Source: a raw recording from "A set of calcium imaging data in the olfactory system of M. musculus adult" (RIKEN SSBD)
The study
In vivo two-photon GCaMP imaging of the adult mouse olfactory system (sensory neuron cell bodies, their axon terminals in glomeruli, mitral/tufted cells), comparing activity during nasal airflow and during odors at several dilutions.

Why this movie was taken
It is one odor trial of many, not chosen for what it shows, so it may be uneventful. A living, tracheotomized mouse expresses the calcium sensor GCaMP3 in olfactory bulb mitral/tufted cells; that these are dendrites in glomeruli is inferred. Octylamine 1:100 (inferred from the file label) is given for 12 s. Onset at about 55 s is inferred from other trials, not recorded; artificial sniffing, one cycle per 0.6 s, is also inferred. Both panels show the same 262 x 24 µm strip, 0.66 µm per pixel. Top: fluorescence (gray). Bottom: dF/F against the 48-53 s mean, 4 µm blur: black no change, red +30%, yellow +80%, white +150% or more, blue -25%, cyan -50%. 310 frames, 0.090 s apart, each the mean of 3 scans, cover 48.0-75.9 s of an 81 s recording. No motion or bleaching correction, so drift can mimic signal.

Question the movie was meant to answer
Does fluorescence in this strip change around the odor period, and if so when, where and in which direction?

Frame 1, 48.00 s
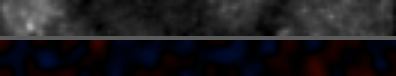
Mitral and tufted cells, the output neurons of the olfactory bulb, are close to rest here. Each typically sends one apical dendrite into a single glomerulus, where its tuft receives glutamate from sensory axons that share one odorant receptor, both directly and through external tufted cells. Periglomerular and granule cell inhibition restrains them, so an odor can excite some glomerular outputs while suppressing others. GCaMP3 reports the calcium that enters as these dendrites depolarize and fire, but it smooths activity over hundreds of milliseconds, so single 0.6 s sniffs may be only faintly resolved.

The GCaMP3 baseline is uneven: a strong patch at one end of the strip, with a compact bright spot, and two dimmer, mottled patches farther along, separated by darker tissue. These are probably dendritic tufts of neighboring glomeruli, with the spot perhaps a thick dendrite or a cell body, though brightness also depends on expression and depth and does not by itself mean activity.

Against the pre-odor mean, dF/F shows only weak, scattered rises and dips that do not follow the patches, as expected from noise plus modest ongoing activity. The trial now tests whether octylamine, an amine, excites, suppresses or bypasses these particular outputs.

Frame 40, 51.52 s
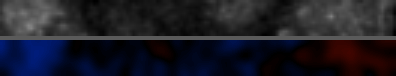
Glomerular output is already rhythmic before the expected odor onset. GCaMP3 in the brightest presumed glomerulus pulses about every 0.6 s, the inferred artificial sniff cycle, so its mitral and tufted dendrites are probably driven by airflow. Two early crests reach about +13 to +16% dF/F (48.4 and 48.8 s); later pulses run between about -9% and the pre-odor mean, and the present dip is one trough, not a lasting fall. The trough covers most of the patch and stops near its edge, as expected if dendrites there share input and are electrically coupled.

The middle patch and the dark tissue beside it pulse in step, by about 5 to 7%, so some of this rhythm may be tissue movement or out-of-focus light. The glomerulus at the opposite end shows little of it; its brief rise to about +5% near 51.4 s is its largest so far.

In other work, olfactory bulb output neurons lock to sniffing even without odor [PMC7378796], and sensitivity to airflow differs between glomeruli [PMC13116878]. Because the reference mean includes these pulses, "below mean" need not mean suppressed below rest. None of this can yet be credited to octylamine.

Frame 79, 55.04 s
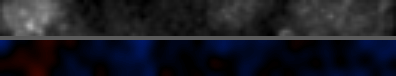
The presumed tufts show no sustained change as the inferred odor onset arrives; the brightest one goes on pulsing with the inferred sniff rhythm. Its calcium troughs at about -4% dF/F at 52.7 s and -10% at 53.2 s, crests at about +11% at 53.6 s, dips slightly, and stands near +2% at 55.0 s. These reversals fit airflow-driven drive whose strength differs from one cycle to the next, with local network activity and external tufted cell bursting possibly adding to it. The middle patch and the tissue between rise and fall with it by a few percent, so small movements probably contribute.

The opposite tuft's rise near 51.4 s has vanished by 52.2 s, and it still shows no clear 0.6 s rhythm. Its dendrites probably receive less airflow-driven input.

Nothing yet exceeds the earlier pulses, so there is no octylamine response. Odor must still reach the epithelium and drive sensory axons, so a real response could lag valve opening; it should rise well above this rhythm and persist over several sniffs.

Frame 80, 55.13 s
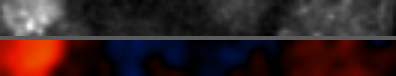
The mitral and tufted dendrites of the brightest presumed glomerulus have abruptly taken up calcium together. Within one 0.09 s frame, GCaMP3 dF/F climbs from about +2% to about +35% across almost the whole tuft (some +25 to +45% from place to place), and drops off steeply at its border. That is more than twice the largest pre-odor pulse. The tuft's texture brightens in place and the tissue beside it hardly changes, so drift or a general brightness change is an unlikely cause.

Such a synchronous, glomerulus-wide rise probably reflects a volley from sensory axons sharing one receptor, amplified by external tufted cells, glutamate spillover and dendritic coupling. Its timing near the inferred onset makes octylamine the leading explanation, but an unusually strong airflow-driven burst is still possible until the rise persists or repeats.

The opposite tuft reaches about +8%, slightly above its largest earlier fluctuation of about +5%, so it may be starting to respond too. The middle one does not.

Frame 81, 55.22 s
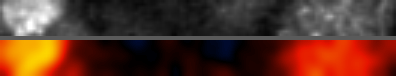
A second glomerulus has joined the response: mitral and tufted dendrites in the opposite tuft go from about +8% to about +36% dF/F within one frame, over most of the patch and well above their earlier wandering. Their faint rise at 55.13 s was probably the start of this. The brightest glomerulus keeps loading calcium, reaching about +65%.

The middle tuft and most of the tissue between stay near the pre-odor mean. Calcium is therefore entering selected glomeruli, which argues against a general brightness or focus change. Probably octylamine, arriving with one sniff, engages receptors feeding both active tufts but hardly those feeding the middle one.

The second tuft trails by about 0.1 s. Its receptor may be less sensitive, its input may build more slowly, or its mitral and tufted cells may prefer a later phase of the sniff; output neurons in other work lock to different sniff phases [PMC7378796]. A smaller response crossing the noise later could look the same. Near-simultaneous recruitment also fits an airflow-driven burst, so persistence over further sniffs remains the test.

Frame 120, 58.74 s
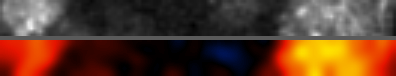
Both responding glomeruli fire with every sniff for about 3.5 s, six inferred cycles, which favors octylamine over a single airflow burst. In the first tuft the mitral and tufted dendrites load calcium to about +88% dF/F at 55.4 s and +98% at 55.95 s, then crest about every 0.6 s with shrinking height, down to about +56% at 58.4 s. Between crests calcium falls by 20 to 40 points, so drive largely pauses within each cycle. The present +34% lies near a trough; averaged over whole sniffs the tuft has fallen from about +80% to +40%.

The opposite tuft peaks later and higher, near +120% at 56.1 s, with shallower ripples on a high plateau, and averages about +70% now. The late starter leads, so its receptor is probably not simply less sensitive. Its crests trail those of the first tuft by about 0.18 s, as expected if the two outputs prefer different sniff phases.

Because one tuft fades sooner, falling odor supply or bleaching alone is unlikely; adaptation, presynaptic inhibition or periglomerular inhibition probably differs between glomeruli. Tissue bordering the first tuft follows it to about +45%, perhaps neighboring dendrites or out-of-focus light. Part of the middle tuft slips to a few percent below baseline late in this interval.

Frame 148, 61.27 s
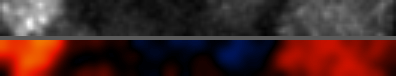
The two glomeruli now pulse almost in opposition within each sniff, while both lose average calcium. Mitral and tufted dendrites in the first tuft crest at about +49% dF/F at 58.9 s, +39% at 59.6 s and +33% at 60.1 s, with troughs deepening to about +11% at 60.5 s, then crest at about +36% at 60.7 s and climb again now, at +38%. The opposite tuft crests at about +72% at 59.2 s, +57% at 59.7 s, +50% at 60.4 s and +40% at 61.0 s, and is now in a trough near +22%. Which tuft looks stronger therefore depends on the moment within the sniff.

The opposite tuft's crests trail by about 0.27 s, later than at first. Its mitral and tufted cells may fire progressively later as their drive weakens; adaptation delays mitral and tufted responses in awake mice too, though by only milliseconds to tens of milliseconds [PMC4672005]. Inhibition from the first glomerulus could also hold it back early in each cycle, but two different preferred phases would look the same.

The first tuft's average stops falling, from about +24% near 60 s to nearly +30%, so adaptation is not its only control. The middle tuft has slipped about 3 to 8% below baseline, consistent with weak inhibition, drift or bleaching.

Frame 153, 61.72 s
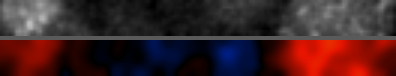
One sniff cycle carries the two glomeruli through opposite phases of output. Mitral and tufted dendrites in the first tuft crest at about +42% dF/F at 61.36 s and fall to about +15% by 61.72 s. The opposite tuft is in its trough, near +17%, as the first crests, then rises to about +31% at 61.63 s and is still near +28%. The exchange of rank is therefore part of the repeating 0.6 s alternation, not a separate event, and neither tuft has changed its lasting level much.

The fall in the first tuft shows how quickly calcium leaves these dendrites once a sniff's volley is over, so GCaMP3 resolves single cycles here. Its crest is the highest since about 59 s, so sensory drive is still effective six seconds into the response.

Opposite changes within half a cycle argue against a shared shift in odor supply, bleaching or uniform focus drift. Probably the two outputs lock to different phases of the sniff, as mitral and tufted cells do in other work [PMC7378796]; reciprocal inhibition could sharpen the alternation but is not needed for it.

Part of the middle tuft stays slightly below baseline, without large pulses of its own.

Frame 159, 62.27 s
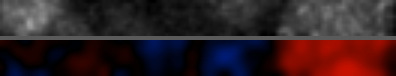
The first glomerulus nearly misses a sniff. A full crest was due at about 61.95 s, but its mitral and tufted dendrites manage only a shoulder near +17% dF/F at 61.8 to 61.9 s, then lose calcium across the patch and reach about +1%, the pre-odor mean, at 62.27 s. That is its lowest value since the response began, although the inferred 12 s odor period should still be running.

The opposite tuft does not miss the beat. It troughs at about +14% at 62.0 s, crests at about +24% at 62.18 s and is easing again, about a quarter of a second after the first tuft's failed crest. Octylamine and airflow therefore probably still reach the nose, and the failure is local to one glomerulus.

Receptor adaptation may have weakened its input so far that some sniffs no longer recruit external tufted cells, or periglomerular inhibition left by the strong preceding cycle may have blunted this one. Whether the next sniff reloads the tuft will separate a skipped beat from termination.

Part of the middle tuft stays slightly below baseline.

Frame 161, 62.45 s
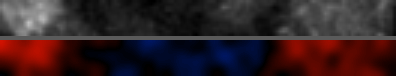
The first glomerulus answers the next sniff after nearly missing one. Its mitral and tufted dendrites go from about +1% dF/F at 62.27 s to +5% at 62.36 s, then jump to about +17% across most of the tuft at 62.45 s, reaching nearly +25% in places. The tuft brightens in place and adjoining tissue barely changes, as expected if its dendrites are driven together. The time since the last full crest, about 1.1 s and still rising, is close to two inferred sniff cycles, so the rhythm has kept its beat through the weak pulse.

So quick a return means sensory input was still available and only one cycle's output was reduced. Receptor adaptation alone fits poorly, because it should not reverse within one sniff. A passing increase in periglomerular inhibition, a failed external tufted cell burst or one less effective sniff are all plausible.

The opposite tuft eases over the same frames from about +19% to +12%. It was already past its own crest at 62.18 s, so this is the continuing phase difference and not evidence that the first tuft inhibits it. The middle tuft stays slightly below baseline.

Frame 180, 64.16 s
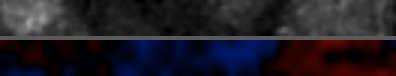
Both glomeruli still answer each sniff, but weakly, and return close to rest between cycles. Mitral and tufted dendrites in the first tuft crest at about +23% dF/F at 62.54 s, +15% at 63.08 s and +19% at 63.80 s, with troughs of about +6% and then +1%; the present +1% is another trough. The opposite tuft crests at about +20% at 62.81 s, +16% at 63.44 s and +10% at 63.98 s, each about a quarter of a second after the first, with troughs down to about +2%. The two therefore keep alternating as their average levels fall.

The first tuft's crest heights rise and fall while those of the opposite tuft shrink steadily, so the first is probably under more variable local control. External tufted cell bursts and periglomerular inhibition could vary its gain from sniff to sniff. The steady decline in the opposite tuft fits adaptation of its sensory input, growing inhibition, or both.

Strict alternation need not mean mutual inhibition; strong lateral inhibition is scarce between mouse glomeruli in other work [PMC6367436], and different preferred sniff phases would suffice.

The middle tuft averages about -6%, with its lowest part near -10%, consistent with weak inhibition or slow bleaching.

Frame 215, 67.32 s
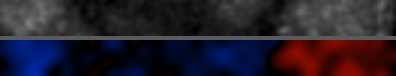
The odor-evoked output has worn down to small sniff pulses around the pre-odor level, and then the two glomeruli part. Mitral and tufted dendrites in the first tuft crest at about +14% dF/F at 64.3 s and +17% at 65.0 s, nearly miss the next beat and sink to about -12% at 65.9 s, then manage only +5% at 66.15 s and +9% at 66.8 s. The opposite tuft's crests dwindle from about +9% at 64.6 s to +2% at 66.4 s, still about a quarter of a second behind.

Such steady fading under continued sniffing fits adaptation of the sensory input together with local inhibition, while the skipped beat in the first tuft again looks local.

From about 66.9 s the pattern changes. The opposite tuft climbs to about +12% by 67.32 s, above its recent crests, while the first falls to about -11%. The inferred odor end is about 67 s, so this could be the start of an off-response in one and a loss of drive in the other; sizes so far are small.

The middle tuft averages about -7%, and the tissue between tufts is a few percent low too, so part of that dip may be drift or bleaching and not inhibition.

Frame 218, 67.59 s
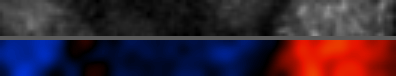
The opposite glomerulus is being driven hard again, close to the inferred end of the odor. Calcium in its mitral and tufted dendrites climbs in each frame from about +12% dF/F to about +32% across most of the tuft, its largest signal since about 61.6 s. Its dendritic texture brightens in place while the middle of the strip hardly changes, so a focus shift is a weak explanation.

An off-response is now the leading one: falling odor could release the tuft from inhibition, or relieve desensitized sensory neurons. The rise comes about 12 s after the first odor response, which matches the exposure, and three further octylamine trials at this site show the same rise within about 0.2 s of the same time. A spontaneous late burst is therefore unlikely. In other work, neurons around glomeruli respond to odor offset, with a delay set by odor duration [PMC3578271].

The first tuft sinks slightly further, from about -11% to -15%. The opposite changes fit lateral inhibition, but also loss of odor drive in one glomerulus beside release in the other. The middle tuft remains about 8% below baseline.

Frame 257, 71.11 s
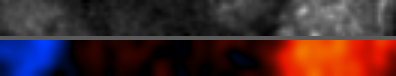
The opposite glomerulus has entered a second sustained phase of output, as expected of an off-response. Averaged over sniffs, calcium in its mitral and tufted dendrites reaches about +55% dF/F by 68.5 s, peaks slightly higher near 69.6 s and is about +49% now. Crests every 0.6 s (about +59 to +62%, then +53%) ride on this plateau, so the drive is renewed with each sniff. Release from odor-evoked inhibition or recovery of sensory input is probable; slowly clearing octylamine remains possible.

The first tuft settles near -16 to -21%, deeper and longer than any pre-odor trough, and its own sniff pulses almost vanish, from about 10% before the odor to about 1%. The middle patch and the tissue between still pulse by 3 to 4%, so airflow and movement continue. The first tuft has therefore probably lost its airflow-driven drive, through suppression or lasting adaptation. Three other trials show a similar late dip at the same time, and its texture has shifted by less than a micrometer, so random focus drift is unlikely.

The middle tuft returns to about its pre-odor mean. Bleaching cannot reverse this way, so weak odor-period inhibition or a slow tissue shift fits its earlier dip better.

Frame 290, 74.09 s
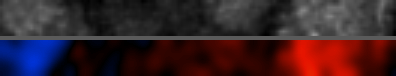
The opposite glomerulus is coming down from its second phase of output while still answering each sniff. Crests of calcium in its mitral and tufted dendrites shrink steadily, from about +54% dF/F at 71.3 s through +44% at 71.9 s and +40% at 73.2 s to +37% at 73.7 s, and the troughs from about +39% to +26%, where it stands now. The outer margin of the tuft, beyond the core, pulses with it, from about +17% at the last crest to +7% now, so its present faintness belongs to the trough.

The drive is probably waning rather than stopping, because each sniff renews it. A response that builds near the inferred offset and fades over several seconds fits an off-response, perhaps as inhibition rebuilds or sensory neurons return to their resting state. Clearing of residual octylamine could look similar.

The first tuft stays near -15 to -20%, with little pulsing and no clear rebound as its neighbor loses calcium. That gives little support for direct lateral inhibition from the opposite glomerulus; independent suppression or lost airflow drive fits better. The middle tuft stays about 2% above its pre-odor mean.

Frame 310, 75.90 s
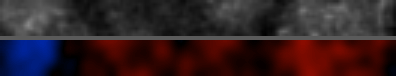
The opposite glomerulus winds down in sniff-locked pulses. Calcium in its mitral and tufted dendrites crests near +35% dF/F at 74.37 and 75.00 s and near +28% at 75.54 s, with troughs falling from about +26% to +18%, and ends near +13%. The roughly 0.6 s spacing matches the inferred sniff cycle and the rhythm seen throughout the response, so each sniff still drives these dendrites, now with less force. The margin pulses along with the core, as expected of one tuft sharing its input.

The first tuft dips two or three points deeper at the two largest crests, so rhythmic tissue motion may contribute slightly, but far less than the opposite tuft's swings of 10 points or more. It eases from about -17% to -12%, still below its pre-odor level. A partial return is consistent with airflow-driven output beginning to recover; slow focus drift is less likely because the texture has barely moved.

The middle tuft stands about 4 to 6% above its pre-odor mean, as does the tissue between to a lesser degree, so some slow general change remains in the strip.

Overall, two glomeruli were excited near odor onset and followed sniffs at different phases; one ended below baseline, while the other had a second, offset-like response now fading.

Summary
Mitral and tufted cells send apical dendrites into glomeruli, where sensory axons sharing one receptor excite them and local interneurons restrain them. GCaMP3 here resolves the inferred 0.6 s sniffs. Before 55 s the first presumed tuft pulsed with them by about 10%; the opposite one hardly did. At 55.13 s the first tuft took up calcium across its width, and at 55.22 s the opposite tuft clearly followed. They peaked near +98% and +120% dF/F around 56 s, then faded sniff by sniff, the first sooner. The opposite tuft's crests trailed by about 0.18 s at first and 0.27 s later, so the two alternated within each cycle. Both were near baseline by about 66 s. From about 67 s, near the inferred odor end, the opposite tuft rose again to about +55%, then waned in pulses, while the first settled near -15 to -20% and almost stopped pulsing. The middle tuft was never clearly excited. Probably receptor-specific input, adaptation and local inhibition shaped these courses.

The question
Largely answered. Fluorescence clearly changes around the inferred odor period. Two tufts brighten almost together (55.13 and 55.22 s) while tissue between hardly changes, so drift is an unlikely cause. Both carry 0.6 s pulses that shrink over about 10 s; brief exchanges of rank between them are phase differences within a sniff. Near 67 s the opposite tuft rises again as the first falls below baseline, and at 75.9 s both differences persist but are smaller. Three other octylamine trials at this site repeat the onset, both fades, the second rise (within about 0.2 s) and the late dip, so these are tied to the stimulus protocol. The middle tuft's dip of about 7% also repeats and reverses after the odor, but is small and partly shared by neighboring tissue. Without recorded valve timing or a no-odor control, octylamine cannot be separated from a change in airflow.

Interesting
1. The opposite tuft's second rise, about 12 s after the first, is probably an off-response, through release from inhibition or recovery of desensitized sensory neurons. Confidence is high that it repeats with the protocol, moderate that offset caused it. Vary odor duration while recording odor concentration, and image sensory terminals alongside the dendrites.

2. The two tufts' sniff pulses drift from a 0.18 s to a 0.27 s lag, nearly opposite phase. Confidence is high in the lag, low in its mechanism: different preferred sniff phases, weakening drive or inhibition between glomeruli. Record sniff phase, change sniff rate, and block GABA receptors locally.

3. The first tuft's late dip comes with loss of its own sniff pulses while other tissue keeps pulsing, which suggests suppressed airflow-driven output. Its failure to rebound as the opposite tuft faded gives little support for direct mutual inhibition. Confidence is moderate. Co-express a calcium-insensitive red marker and compare with airflow-off and blank trials.

